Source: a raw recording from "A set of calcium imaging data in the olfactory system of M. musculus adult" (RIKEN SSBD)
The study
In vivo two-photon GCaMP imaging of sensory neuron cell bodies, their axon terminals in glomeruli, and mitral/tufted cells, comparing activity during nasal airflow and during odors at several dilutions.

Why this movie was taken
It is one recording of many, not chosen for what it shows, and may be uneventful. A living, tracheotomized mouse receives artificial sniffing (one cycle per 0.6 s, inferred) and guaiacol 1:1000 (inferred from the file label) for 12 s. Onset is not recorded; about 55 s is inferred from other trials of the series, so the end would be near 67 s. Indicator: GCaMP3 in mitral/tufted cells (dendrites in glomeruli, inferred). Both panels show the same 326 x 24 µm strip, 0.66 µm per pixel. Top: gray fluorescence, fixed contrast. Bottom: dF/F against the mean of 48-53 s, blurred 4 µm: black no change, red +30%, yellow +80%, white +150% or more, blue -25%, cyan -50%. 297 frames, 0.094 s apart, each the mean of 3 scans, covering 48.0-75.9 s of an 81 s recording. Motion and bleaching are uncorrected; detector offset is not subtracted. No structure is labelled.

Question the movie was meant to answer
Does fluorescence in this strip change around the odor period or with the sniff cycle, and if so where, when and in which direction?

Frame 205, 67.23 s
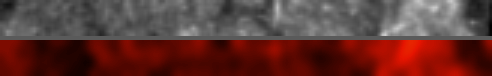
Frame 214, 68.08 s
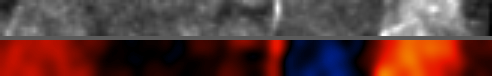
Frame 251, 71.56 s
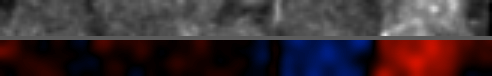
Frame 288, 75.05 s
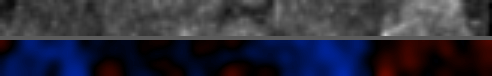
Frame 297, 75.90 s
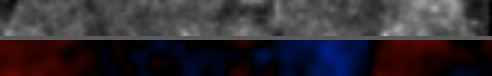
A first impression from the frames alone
The most strongly excited glomerulus stays below its airflow baseline for over 8 s after the odor and loses its sniff rhythm. Seen: the tufts cross baseline near 67.6 s and remain about 8-10% below it to 75.90 s. Their per-sniff swing is about 2%, against 7% before the odor, while both end patches still pulse. Losing mean and rhythm together points to lost airflow-driven input rather than simple subtraction. Inference: fatigued or presynaptically inhibited axons, or lasting inhibition of the tufts. Continuing airflow responses at both ends and the sharp borders argue against general bleaching or defocus. The strip does not show recovery, so the duration is only a lower limit.

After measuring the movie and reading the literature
Strongest odor responder pulses less to airflow afterwards
After a 12-second odor, the most strongly excited glomerulus in this strip of mouse olfactory bulb stays dimmer than before the odor and keeps only about 30% of its sniff-by-sniff pulsing for at least 8 s, in 4 of 4 trials from one animal, while the two ends of the strip keep most of theirs.

First, what is missing. No movie here shows sensory axons, an odor-free trial, a weaker dilution or stopped airflow, so the cause is untested, and everything comes from one glomerulus in one animal.

What is seen is firm. The patch most strongly excited by guaiacol (G) falls through its pre-odor level at 67.70 s and stays below it to 75.9 s. The drop is about 18% on a linearised scale and about 9% on the color panel, which keeps the detector offset. Its sniff pulse shrinks from 15.7% to 4.3% of baseline. The same happens in 4 of 4 trials: level -16 to -22%, rhythm ratio 0.28-0.31. In each trial, 0 of 44 overlapping post-odor windows reach even the smallest pre-odor pulse or level. The rhythm is reduced, not abolished, and part of the residue may be scattered light: gaps between glomeruli pulse more, and the residue lags its former phase.

The raw data were excerpted and averaged (3 scans per frame, a 24-µm strip, a 28-s excerpt, fixed contrast and gamma). A 0.094-s frame still samples a 0.6-s sniff about six times, equally before and after. Undoing gamma or not leaves the ratio alike. Drift is under one display pixel and neighbours keep their structure. The excerpt does hide recovery, and the undershoot percentage depends on the offset. A strip cannot exclude small axial movement, but unchanged neighbours make it unlikely.

The other areas are not untouched. The left end keeps 0.75-0.88 of its rhythm and the right end 0.65-0.90, so airflow continued, perhaps slightly weaker. The middle patch keeps only 0.39-0.74. In trial 1 the left end and middle also end about 10% low.

Why would G do this? Losing airflow-driven excitation would lower the mean and flatten the rhythm together, and published habituation and suppression mostly trace to reduced input. Peripheral adaptation is therefore the leading account (0.4), ahead of presynaptic inhibition (0.2) and lasting postsynaptic inhibition (0.27). The first reader's claim that joint loss excludes inhibition is too strong, since inhibition could remove both. My own tests do not settle it. Inside G, loss follows the pre-odor pulse, but also resting brightness and odor response. A scaling of loss with odor response across the strip disappears when G is left out, with signs differing between trials, so I do not claim it.

The nearest paper opened, PMC4585128, reports weakened odor responses after long odor. What remains is the reduced airflow rhythm and lowered floor in the seconds after odor. The likely source, Iwata et al. 2017, could not be read, and its Figure 5 or S5 may plot these traces. Imaging the axons of G, and trials without odor, would decide.

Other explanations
Presynaptic (GABA-B or dopamine) inhibition of axon terminals, 0.20 (part of the 0.6). For: known gain control of this input (PMC8578712). Against: lasting over 8 s without odor is unproven.

Lasting postsynaptic inhibition or after-hyperpolarization of M/T cells, 0.27. For: would lower mean and rhythm together, and GCaMP3's supralinear response would shrink small signals at low calcium. Against: needs over 8 s with almost no recovery. Includes lateral inhibition from the right end, about 0.05: that end is up 55% at 68-70 s but decays to +17% by 73-75.9 s while G stays at -18%.

Raised pre-odor baseline, for example trace odor before onset, 0.08. For: no airflow-only trial; in trial 1 the left end (-11%) and middle (-9%) also end below baseline, and the left end ends at -1.5 to -5.6% in the others. Against: these falls are smaller than G's, and the middle returns to within 2% of baseline in trials 2-4.

Bleaching, drift or focus, under 0.03. Against: F0 restored in every trial, stable neighbours.

Airflow weakened, under 0.02 as the whole cause. Against: ends keep 0.65-0.90 of their rhythm at the same rate. For: those ratios are all below 1, so a small general weakening is possible.

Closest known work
Nearest opened: PMC4585128 (passages). After 30 s odor, glomerular M/T responses to later odor pulses fall to about 70% at 1 min and recover by 6 min, attributed to the periphery. Same: past odor weakens a glomerulus. Left as new: a sub-baseline floor and a reduced airflow rhythm in the seconds after odor, in one glomerulus.

PMC8059884 (passages): M/T suppression with glutamate below baseline; its window ends 0.5 s after odor. Cites Lecoq 2009 on peripheral adaptation (PMC6666444, not in the open collection).

PMC13116878 (passages): basal glomerular activity falls when a nostril is plugged, so a lower floor exists; no prior-odor effect in passages read.

PMC8578712 (passages): GABA-B sets input gain; supports a rival.

PMC5719977 (passages): mitral cells adapt to continuous odor; no post-odor airflow rhythm in passages read.

PMC3578271 (passages): OFF and INHIBITED juxtaglomerular cells; inhibition is during odor.

PMC6597857 (passages): clean-air responses rare in its M/T cells.

PMC3027679, PMC8127944 (keyword passages), PMC11908152 and PMC7329849 (keyword searches, no match): nothing matching found.

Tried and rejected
Complete loss of rhythm: rejected, about 30% remains.
Graded loss with odor response: my pooled columns gave rho -0.44 to -0.80 for level, but this depends on including G and is inconsistent without it; dropped.
Pixel map as proof of an airflow floor: not decisive.
Loss private to G: rejected for rhythm; the middle keeps only 0.39-0.74. In trial 1 the middle also drops 5-9%.
Drift, focus, bleaching, saturation, duplicates: rejected.
Display gamma: ratio in G unchanged at 0.28-0.33.
Recovery rate: not measurable in this window.
A bright line at G's left edge (x 272-282) rises 49-66% at 68-70 s (seen) and was left out of G.

